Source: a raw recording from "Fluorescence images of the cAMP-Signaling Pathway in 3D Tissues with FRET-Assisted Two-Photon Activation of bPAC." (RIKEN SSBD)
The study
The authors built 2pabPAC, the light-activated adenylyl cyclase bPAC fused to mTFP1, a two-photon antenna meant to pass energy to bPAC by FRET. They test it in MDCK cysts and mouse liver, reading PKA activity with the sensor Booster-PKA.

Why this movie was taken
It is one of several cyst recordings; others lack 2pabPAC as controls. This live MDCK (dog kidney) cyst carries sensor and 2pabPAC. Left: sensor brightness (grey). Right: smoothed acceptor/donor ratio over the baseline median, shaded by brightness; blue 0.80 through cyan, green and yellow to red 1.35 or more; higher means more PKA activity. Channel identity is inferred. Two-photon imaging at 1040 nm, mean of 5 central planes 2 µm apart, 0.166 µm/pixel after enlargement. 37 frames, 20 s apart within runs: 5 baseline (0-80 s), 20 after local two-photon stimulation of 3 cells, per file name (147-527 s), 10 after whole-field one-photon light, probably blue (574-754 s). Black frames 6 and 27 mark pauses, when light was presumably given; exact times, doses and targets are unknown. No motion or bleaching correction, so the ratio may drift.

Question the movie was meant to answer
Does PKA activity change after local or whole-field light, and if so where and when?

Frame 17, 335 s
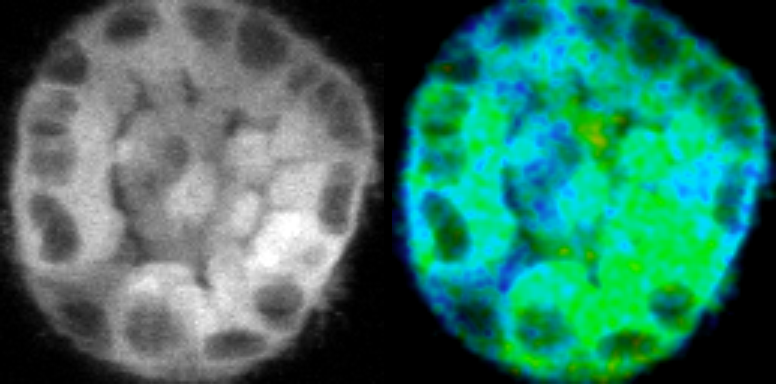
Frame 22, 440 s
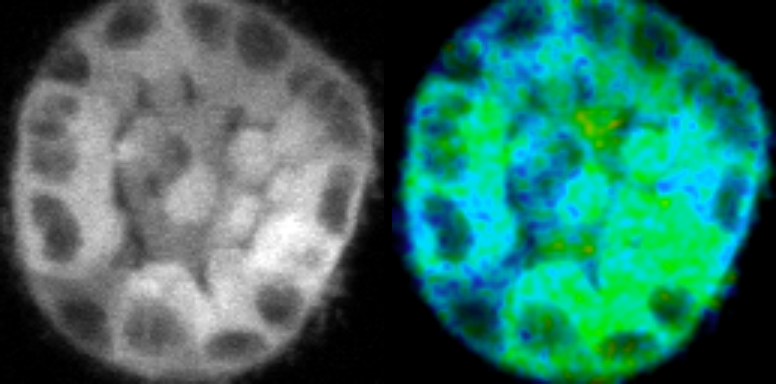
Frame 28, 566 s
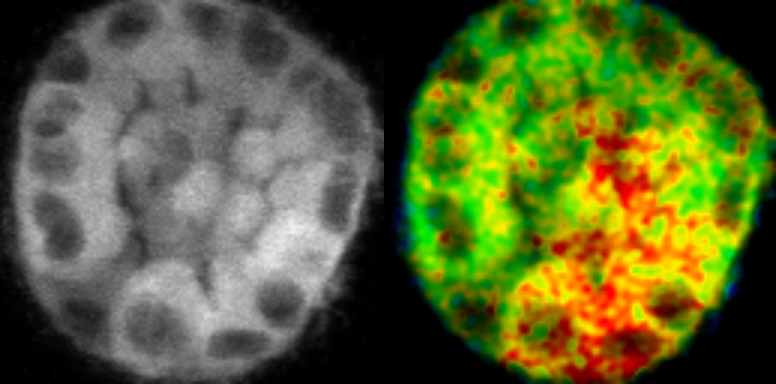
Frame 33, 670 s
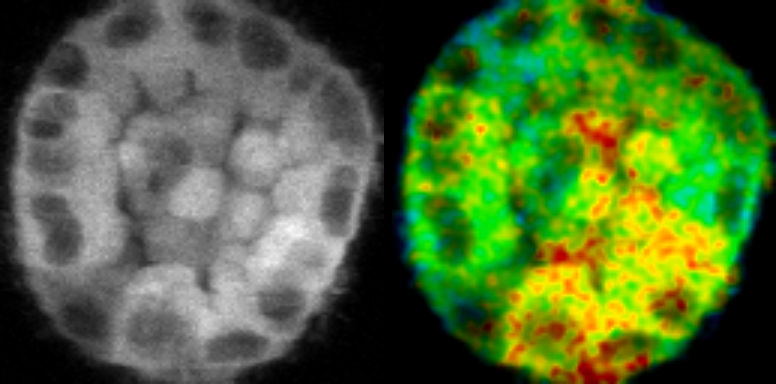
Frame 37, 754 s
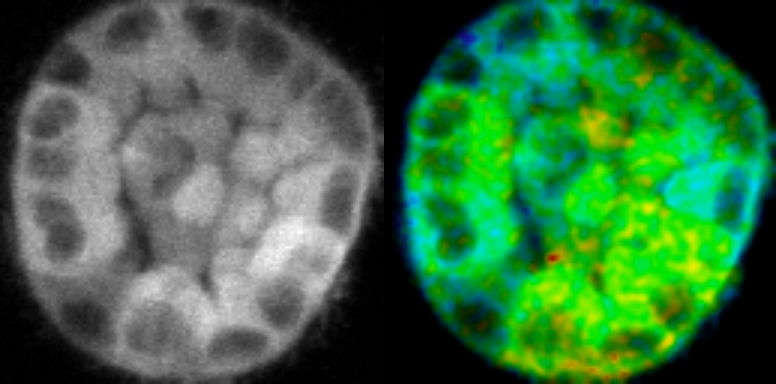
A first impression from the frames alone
One cell shuts off PKA early after a full-size rise, with a sharp border against a slow neighbour. Frames: after whole-field light this cell rises about as much as the bright lower-right cell (notes) but declines first, from about 607 s. By 712-754 s it stands out as a polygon with a crisp edge beside cells still well above rest. A small step was present at rest and it grows during recovery. A smaller rise cannot explain the early fall. Established: phosphodiesterases (PDEs) and phosphatases set the off-rate, and gap junctions can pass cAMP. Inference: this cell may have higher PDE or phosphatase activity, or less residual cAMP, while cAMP exchange with its neighbour is too weak to level PKA activity. A touching pair with similar rises and different off-times is a natural test of coupling.

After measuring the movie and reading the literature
One cyst cell's kinase signal falls a minute earlier
After one whole-field flash on a ball of kidney cells, kinase activity rose by similar amounts in two touching cells but began to fall about a minute sooner in one of them, for a reason that this movie cannot settle.

The cause is untested: there is no cAMP reading, no image of 2pabPAC level, no sensor maximum, no inhibitor and no repeat of whole-field light on this cyst. What follows is one touching pair in one light event.

Whole-field light raised PKA activity across the cyst, and recovery was not synchronous. Flank cell F and the bright cell below it, B, rose nearly equally, 0.218 and 0.229. F began to fall near 594 s; B stayed flat until about 666 s. B was later in 60 of 60 jittered placements, by a median of 72 s. At 634-694 s F kept 0.64 of its rise and B 0.93. The step between them doubled, 0.08 to 0.17, then eased to 0.13.

Noise does not explain this: decline maps from separate frames agree (r = 0.64), and two of two controls changed far less. The movie is a five-plane mean over about 8 µm, smoothed and not motion-corrected. Averaging can mix cells, shift ratio levels and blunt edges; it should not by itself create a 72 s gap, but a small focus change cannot be fully excluded.

The first account needs correcting. F is one of 4 of 16 areas that start falling by 602 s; it looks isolated because its resting ratio was already low. And its fitted linear slope is not greater than B's. The difference is mainly in onset.

My preferred reading, about even odds, is unequal cAMP load under a saturating readout. B is badly described by simple exponential decay and well by a plateau then a fall, and after the delay the two cells have similar time constants, 140 and 120 s. Published bPAC work reports longer responses with longer light and equal maxima at saturation (PMC8522238). So an equal rise does not prove an equal cAMP load. Several results go against this: B's plateau is 0.1 above F's, rises vary from 0.17 to 0.30, and neither rise nor plateau predicts onset. Sensor brightness and resting ratio are poor predictors too. Higher PDE or phosphatase activity in F stays alive: its early drop is the largest of 16, and faster cAMP loss also shortens a plateau.

The border follows a cell outline and is about as wide as edges of two stimulated cells elsewhere. PKA activity was not levelled across it within minutes; gap-junction exchange was not measured.

None of three other 2pabPAC cysts gave reproducible differences, at low power. The record does not mention the effect and the source paper was not found. This is a real, modest timing difference in one pair, of a known kind.

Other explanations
1. Higher phosphodiesterase (PDE) or phosphatase activity in F and the area above it (about 30%). Established: these set off-rates. For: F's drop to 634 s is the largest of 16 (-0.067), and its first two falling steps (-0.037, -0.045) exceed most later ones. Against: fitted slope is not greater; late time constant in frames 31-37 is 135 s in F and 159 s in B, a small difference; across 16 areas early onset goes with shallower, not steeper, slope (rho 0.72, partly built in by the fit). Not excluded: faster cAMP loss would also shorten a plateau. Test needed: cAMP sensor with PDE and phosphatase inhibitors; cannot be run here.

2. Weak cAMP exchange across the border: a condition for either reading, not a cause. For: PKA activity stays unequal, and locally stimulated cells in other4 are sharply bounded. Against: PKA phosphorylation is not cAMP, and a saturating readout can sharpen a gradient. Dye-coupling test cannot be run.

3. Focus shift, movement, bleaching or mixing of overlying cells (about 10%). For: brightness rises about 3% in F and 5.5% above it during the fall, with no motion correction. Against: the left-lower dark area brightens 6.7% yet falls later (634 s), and control changes are much smaller.

4. Uneven light across the cyst (about 5%; a form of unequal load). For: three right-flank areas are early together. Against: B, on the same flank, is late.

5. Earlier local stimulation: not seen at F. It may matter for the left cell, which was stimulated and is also early. Remaining 5%: other causes.

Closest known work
Nearest: PMC8522238 (PACmn; passages opened). Same: bPAC variants, Booster-PKA, larger and longer cAMP-evoked currents with longer light, equal maxima at saturation, bPAC raising resting PKA activity in the dark. Differs: oocytes, flies and hippocampal neurons; no touching pair in a cyst, no cell-by-cell off-times in the passages read. Left as new: only one touching MDCK pair with equal rises and onsets about 72 s apart.

PMC13360413 (passage opened): bPAC-F198Y with a red cAMP sensor; recovery within about 400 s attributed to PDE activity. Differs: cAMP sensor, no neighbour comparison in that passage.

PMC4596023 (passages opened): phosphatase inhibition by DARPP-32 lengthens PKA signals; AKAR3 can be maximally phosphorylated. Differs: striatal neurons, drugs.

PMC11496778 (passages opened): Booster-PKA in MDCK and HeLa, spread by secreted PGE2. Differs: no bPAC shut-off.

PMC5769656 (passages opened): wounding raises cAMP in neighbouring MDCK cells by purinergic signalling. Differs: stimulus and question.

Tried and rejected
- Display clipping behind B's plateau: no clipped pixels.
- Control drift: far smaller than F's change.
- Disc placement: B later in 60 of 60 jitters.
- Sensor brightness as predictor: none.
- Resting ratio as stand-in for leaky 2pabPAC: rho 0.38 here, opposite in other3, none in other2; control other5 has a similar resting spread (0.033 against 0.039).
- Rise or plateau level as predictor of onset: none; this counts against a simple common ceiling.
- Local stimulation at F: none seen.
- Steeper fall in F: not supported by linear fits.
- Early fall unique to F: rejected, 4 of 16 areas.
- Repeat in other cysts: 0 of 3, low power.

